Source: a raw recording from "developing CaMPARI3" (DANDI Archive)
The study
CaMPARI is a fluorescent calcium sensor that violet light converts permanently from green to red while calcium is high. Its fluorescence also dims reversibly on binding calcium, opposite in sign to GCaMP. To develop CaMPARI3, the authors expressed CaMPARI1 and candidate variants in mice with viral vectors and compared them by two-photon imaging of living visual cortex.

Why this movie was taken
It is one of many such recordings, here CaMPARI1 variant 12, delivered by retro-orbital injection of a PHP.N-capsid virus and imaged at 950 nm during visual stimulation (type and timing not stored). Left: fluorescence, fixed contrast; active neurons should darken. Right: same area, fall below each pixel's 85th percentile in this clip, in noise units; dimming is white. Faint flickering mottle is noise; tissue movement, bleaching, stray light or vessel shadows can also show. The clip covers 0 to 59.6 s in 150 frames, 12 raw frames averaged in each (0.4 s), smoothed, with no motion or bleaching correction. It is a 172 × 172 px crop of a 512 × 512 field, placed using the authors' traces, so not a random sample. Spatial scale unknown; orientation may be rotated or mirrored.

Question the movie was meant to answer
Does the variant's fluorescence change during visual stimulation, where and when, and is any change local or shared across the field?

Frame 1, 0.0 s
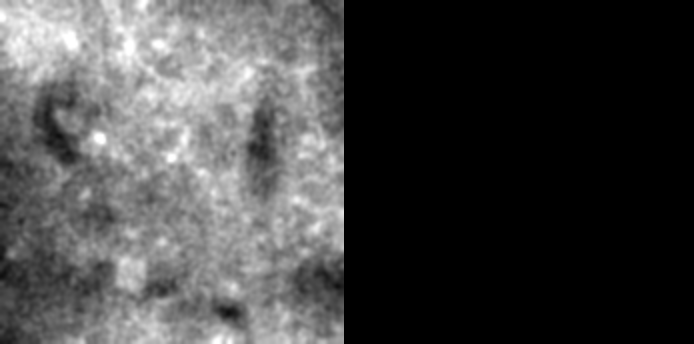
The tissue is superficial mouse visual cortex, about 70 µm down, around layer 1, where few cell bodies sit among apical dendrite tufts and incoming axons. Virally delivered CaMPARI1 variant 12 makes the cells and processes fluoresce. When visual input drives neurons to fire, calcium enters through voltage-gated channels and, at synapses, NMDA receptors. Calcium-bound CaMPARI dims, then recovers as pumps and exchangers clear the calcium. Without violet light there should be no deliberate conversion to red, so the recording tests this reversible dimming: whether single cells or processes respond, or the whole neuropil together.

At the start, the sensor fills a dense, finely textured neuropil with bright puncta, probably cut dendrites, axons or boutons. One compact, evenly bright body low in the field is probably a labelled soma. The curved and elongated dark gaps most likely are blood vessels, which exclude the sensor, or their shadows; they should not be taken for active cells. The dimming map is empty, so the tissue is at or near its brightest level for this clip. That fits low calcium before a response, but also fits fluorescence that simply has not yet bleached, so a resting state remains provisional until dimming appears and recovers.

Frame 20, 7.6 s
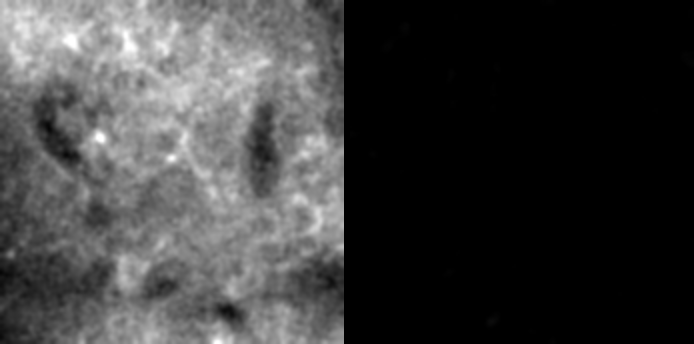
The neurons and neuropil show no convincing local calcium response over these first 7.6 s, but the whole tissue is already losing fluorescence, by about 5%. Some 3% goes within the first 1.6 s and the rest more slowly, with the neuropil, the probable soma and the dark elongated gap all fading together. A loss that begins with the recording and is shared even by the gap is probably bleaching or light-induced switching of the sensor as the laser begins to scan, although a small shared rise in calcium cannot be excluded. The nearly empty dimming map does not argue against it: the map marks only falls below each pixel's 85th percentile, a level set by these bright opening seconds, so early dimming, bleaching or calcium, would hardly register.

Focus also changes slightly. The bright central process switches between two puncta and a continuous strand within about a second, a thin oblique branch becomes clearer beside it by 7.6 s, and the probable soma loses its even outline. Breathing, pulse or small body movements probably shift the brain by a micrometre or so, making fine processes enter and leave the optical section; this is not growth or calcium signalling.

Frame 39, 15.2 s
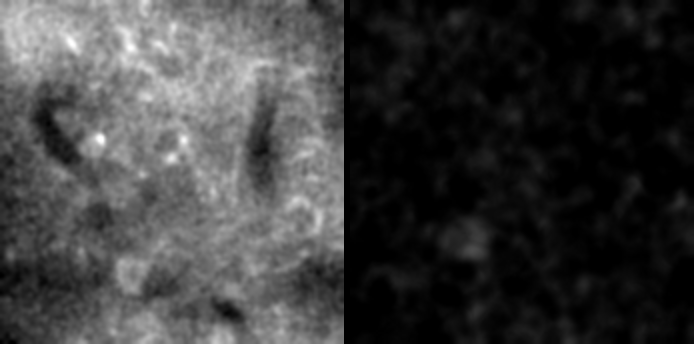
One cell-sized patch now dims faster than everything around it, while the neuropil goes on fading at nearly its earlier pace. The tissue loses about another 4% between 7.6 and 15.2 s, so the weak mottle that fills the dimming map after about 10 s shows fluorescence sinking below the map's reference level, not neuropil starting to respond. Bleaching is probably the main cause, though calcium shared among axons and dendrites or a small focus drift could add to it.

The patch is different. It falls about 6% relative to the rest of the tissue between 13.2 and 14.8 s, then levels off. It is rounded, about the size of a cell body, and lies beside the bright probable soma, which does not dim with it. A fainter neuron whose calcium has just risen would do this, as would a cluster of active processes. Because it has only just appeared, movement remains possible, and it needs to persist and recover to count as a response. The ring-shaped profile near the elongated vessel, probably a soma with an unlabelled nucleus, shows no matching dimming.

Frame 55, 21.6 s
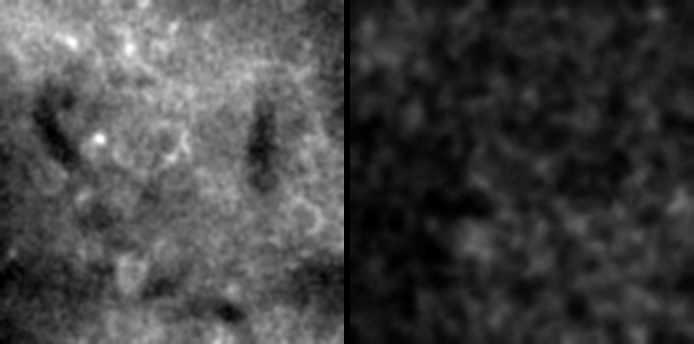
One cell-sized site completes what looks like a calcium transient, and then begins to dim again. After its pause at 15 s the site falls further, reaching its lowest level at 17.2 s, about 13% below its earlier level relative to the tissue, and has nearly recovered by 19.6–20 s. Recovery at a fixed place rules out bleaching, and the fine texture around the site keeps its usual match as it dims, which makes movement less likely. Most likely a weakly labelled neuron fired: calcium entered and bound CaMPARI, then pumps and exchangers cleared it. The two-step fall suggests two bouts of firing, and the several-second course probably combines firing, clearance and sensor kinetics. After 20.4 s the same site dims again, by about 5%, through 21.6 s.

The neuropil shares this time course weakly. It dips around 17 s and rises by 1–2% around and to the left of the site as that recovers, then the field loses about 2.5% from 19.6 to 21.6 s, strongest beside the site and toward the lower right. Calcium in many axons and dendrites could cause these swings on top of the steady fading, but so could small focus shifts. The bright soma only follows the surrounding fall and brightens about 5% by 19.6 s, so it gives no clear response of its own.

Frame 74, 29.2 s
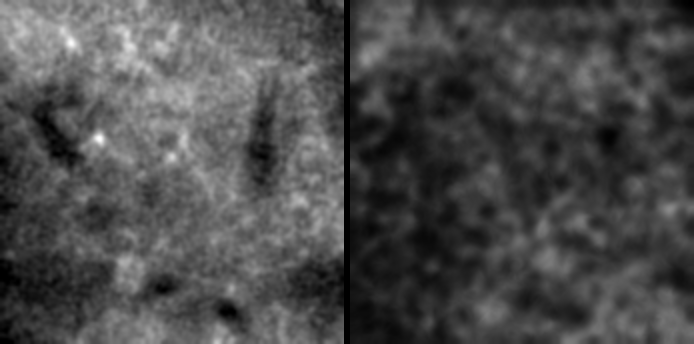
The responsive site finishes a second, smaller dimming, while the neuropil continues to fade slowly. The site stays about 5% below its earlier level until about 22.4 s, then recovers by 23.6–24.4 s and remains steady. Two recovering falls at the same cell-sized place, a few seconds apart, fit renewed firing of the same neuron or cluster of processes better than noise, although the second overlaps a wider dip and movement could add to it.

The field as a whole loses only about 2.5% from 21.6 to 29.2 s, slower than before and without a sharp onset. The upper tissue and lower right lose some 3–4%, the centre and the elongated vessel about 2%. Because the vessel's weak signal falls in proportion much as the centre does, its dark look in the dimming map mostly reflects how little signal it has to lose. Bleaching, which need not be equal everywhere, probably accounts for much of this; slow calcium in axons and dendrites, from visual input or arousal, is possible but not distinguished.

Focus does change: the small central ring and the ring-shaped soma near the vessel lose definition by 29.2 s, so brief dimming at that soma's edge is probably movement. The bright probable soma remains quiet.

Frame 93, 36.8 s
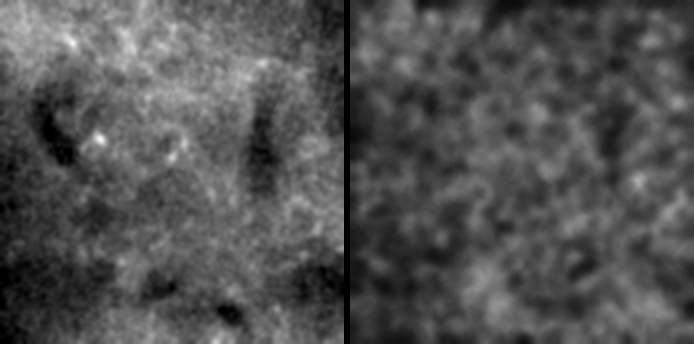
The neuropil goes on dimming slowly, losing about 2% over these 7.6 s, with small dips near 32 and 36 s that partly reverse. By 35.6 s the dimming has reached the centre and the left side, where tissue falls about 4% in two seconds. The elongated vessel still looks spared, but in proportion its loss since the start is close to that of the centre. Calcium could be raised across many axons and dendrites under continued drive; slow bleaching with brief focus shifts explains the course at least as well.

The clearest local change is in the bright probable soma, quiet until now. It looks ring-like at 32.8 s, then loses about 6% between 33.2 and 37 s while the tissue around it loses about 1%, so by 36.8 s it stands out only faintly and a cell-sized dimming patch appears there. The neuron may have fired, letting calcium bind the sensor throughout its cytoplasm. But the image around it also shifts slightly from about 35 s, and the neighbouring dark gap changes shape, so the cell may have partly slipped out of the optical section. Return of the soma would not settle this unless its neighbours stay unchanged.

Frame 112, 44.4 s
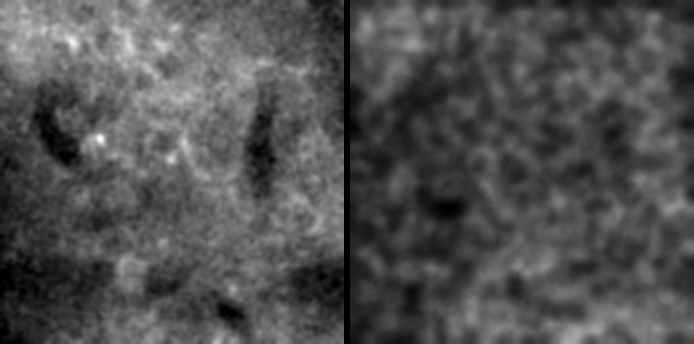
The bright soma regains its signal from about 37.2 to 39.6 s, as the tissue around it shifts back and the adjoining dark gap changes shape again. It dims once more, by about 3%, near 42 s and recovers by 43 s, again with a small local shift. Movement through focus is therefore the likelier cause, as the optical plane would alternately cut its nucleus and cytoplasm. Timing does not decide it, because a recovery of about 2.4 s is as slow as that of the earlier responsive site, so small calcium transients remain possible. At 38.0 s a faint dark-centred outline shows at that responsive site, supporting a weakly labelled cell body there.

The neuropil partly recovers, by about 2% in the centre and left-middle tissue but under 1% over the whole field, and stays dimmed toward the lower right and in the upper left corner. Partial recovery argues against bleaching alone. Calcium may be clearing unevenly from axons and dendrites, though a tilt or drift in focus could also do this.

A small site near the right edge dims about 4% against its neighbours, most at 38.4–39.2 s, and is back by 42 s. It lies by a thin process that changes in clarity, so movement competes with a dendritic or axonal signal. The patch left of centre at 43.2–44.4 s is local brightening of about 3%, the opposite of a calcium response, probably neuropil entering focus.

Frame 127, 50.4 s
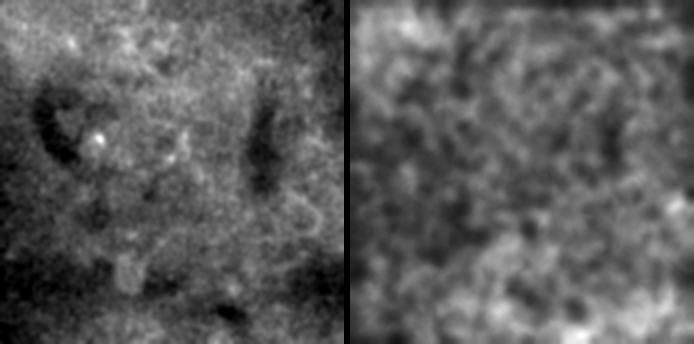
The neuropil dims again over these 6 s, by about 2.6%, unevenly and gradually, with no sharp shared onset. Dimming is strongest in the upper left and along the lower right edge, some 3.5–4%, and reaches the tissue beside the bright probable soma by 49.6–50.4 s, while the left-middle tissue and the elongated vessel lose only about 1–2%. Uniform bleaching alone fits poorly, because the similarly bright centre dims less than the lower edge. Regional calcium in axons and dendrites is possible, but so slow a rise fits focus drift or tilt, perhaps added to bleaching, at least as well.

The small site by the right edge is as bright as usual at 45.6 s, slides slowly down against its neighbours, then dips briefly by about 3% at 50.0–50.4 s. Repeated dimming could be a dendrite or axon responding again, but the neighbouring ring-shaped soma changes in sharpness over the same seconds, so focus is shifting there too. The bright soma follows the surrounding tissue, giving no sign of a burst. The brightening left of centre has gone by 45.6 s, consistent with brief movement.

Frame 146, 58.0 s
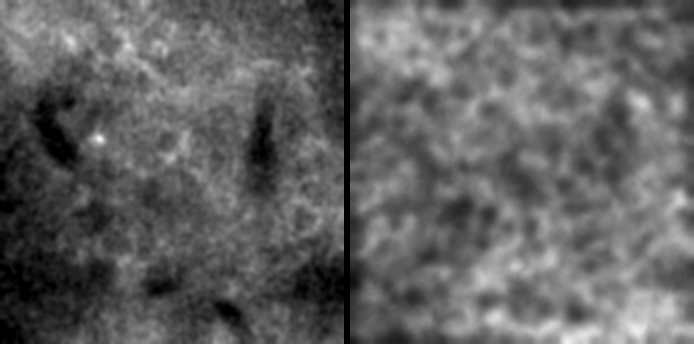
The neuropil stays dim without clear recovery, losing about 1.4% more in 7.6 s, and no neuron produces a convincing new transient. Dimming remains strongest in the upper left and lower right, but the main new loss, about 3%, is in the previously spared left-middle tissue by 58.0 s. Calcium that stayed high in axons and dendrites for this long would need continued drive; accumulating bleaching plus focus drift is probably the simpler explanation.

The bright probable soma blurs at 52.8–53.2 s, returns by 54.4–55.6 s, then loses about 4% to become faintest near 57.2 s, and is beginning to return by 58.0 s. The tissue around it shifts slightly at the same time, the adjoining dark gap becomes sharper and rounder, and the ring-shaped soma near the elongated vessel changes outline. As before, the optical section is probably partly leaving the cell, though a small transient is not excluded.

The right-edge site is not steadily dim. It matches its usual brightness against its neighbours at 51.2–52.8 s, weakens over 53.6–56.8 s and is back by 58.0 s. Such small, irregular swings beside a refocusing soma look more like displacement than dendritic responses. The recovering dimming at 14–20 s, repeated more weakly at 21–23 s, remains the best candidate for local calcium activity.

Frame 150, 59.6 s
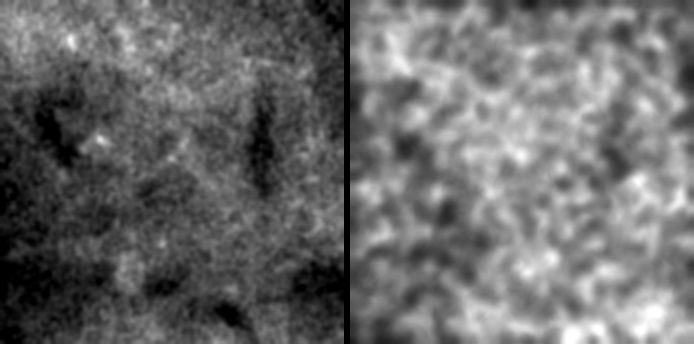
The neuropil dims further as the clip ends, chiefly in the centre, which loses about 4% after 58.0 s. Most other tissue and the elongated vessel lose only 1–2% and the upper left hardly changes, so the dimming map looks more even because the centre has caught up. A fall this fast is not bleaching alone. Synchronous calcium entry into axons and dendrites could produce it, but the tissue also moves: the bright probable soma brightens by about 3%, completing a return that began near 57 s, while the small central ring loses definition. The coarser mottle at 59.6 s is partly noise, and brief spots beside the vessel do not count as responses.

The clip ends before any recovery could separate calcium from displacement. By now the tissue has lost about a fifth of its starting fluorescence, the vessel in nearly the same proportion as the neuropil, which points mainly to bleaching or another loss common to the whole image. The movie therefore offers one plausible local response, at 14–20 s with a weaker repeat by 23 s, and smaller shared swings that remain ambiguous; without stimulus timing, neither can be attributed to vision.

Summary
Superficial visual cortex is mostly neuropil, in which dendrite tufts and axons surround a few cell bodies and vessels. When neurons fire, calcium enters and binds CaMPARI, which dims; pumps and exchangers then clear the calcium and fluorescence returns.

The whole tissue faded from the first second, by about a fifth in 59.6 s, quickly at first and then mostly gradually. The elongated vessel lost nearly the same fraction as the neuropil, so this is probably mainly bleaching or another loss common to the whole image. On top of it, a cell-sized site beside the bright probable soma dimmed from 14 s, was about 13% down at 17.2 s, nearly recovered by 20 s, then dimmed again by about 5% and recovered by 24 s. A weakly labelled neuron or cluster of processes probably fired twice or more. The neuropil made smaller swings, dipping near 17 and 22 s, recovering slightly after 37 s and falling fastest in the centre after 58 s.

The bright soma dimmed by 4–6% near 37 and 57 s and returned within about 2.4 s, as the tissue around it shifted. Movement through focus is the likelier cause, but small transients are not excluded.

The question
The movie answers this partly. Fluorescence changes both locally and across the field. The best local candidate is at 14–20 s (shown at 15.2 s), with a weaker repeat at 21–23 s. It recovers in place, and the texture around it stays matched, so bleaching is excluded and movement is unlikely, though not ruled out. The shared fading (36.8, 50.4 and 59.6 s) runs through the clip from the start, and the dimming map hides its first 8–10 s because its reference level is set by those bright seconds. Partial recovery after 37 s and the abrupt central fall at the end argue against bleaching alone, but not against movement. In other CaMPARI1 recordings, some visual cortex neurons dimmed during 4 s drifting gratings (PMC9871923), so the local time course is plausible for a visual response. Without stimulus times, however, neither change can be tied to vision, and this one clip cannot establish how well the variant works.

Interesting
1. The responsive site is weakly fluorescent, while its brighter neighbour shows no convincing response. A faint dark-centred outline appears there at 38.0 and 58.0 s, so it could be a neuron with low expression or raised resting calcium; a knot of processes remains possible. Confidence is low to moderate; a z-stack, a structural red label and repeated stimuli would tell.

2. Several cell bodies appear as rings with dark centres, notably near the elongated vessel at 15.2 s. The sensor is probably kept out of the nucleus, so which part of the cell is in focus alters its apparent signal. Confidence is moderate on exclusion and low on cell type; a nuclear label, z-stack and interneuron and astrocyte markers would test both.

3. Small swings of 1–2% ride on the shared fading, and the neuropil dips with the responsive site at 17 and 22 s. They could be local network calcium, arousal, or greater light absorption by blood, which can mimic activity in two-photon recordings even with plain GFP (PMC12119086). Confidence is low; pupil and running records, a calcium-insensitive fluorophore and vessel-diameter imaging could separate calcium, blood and movement.

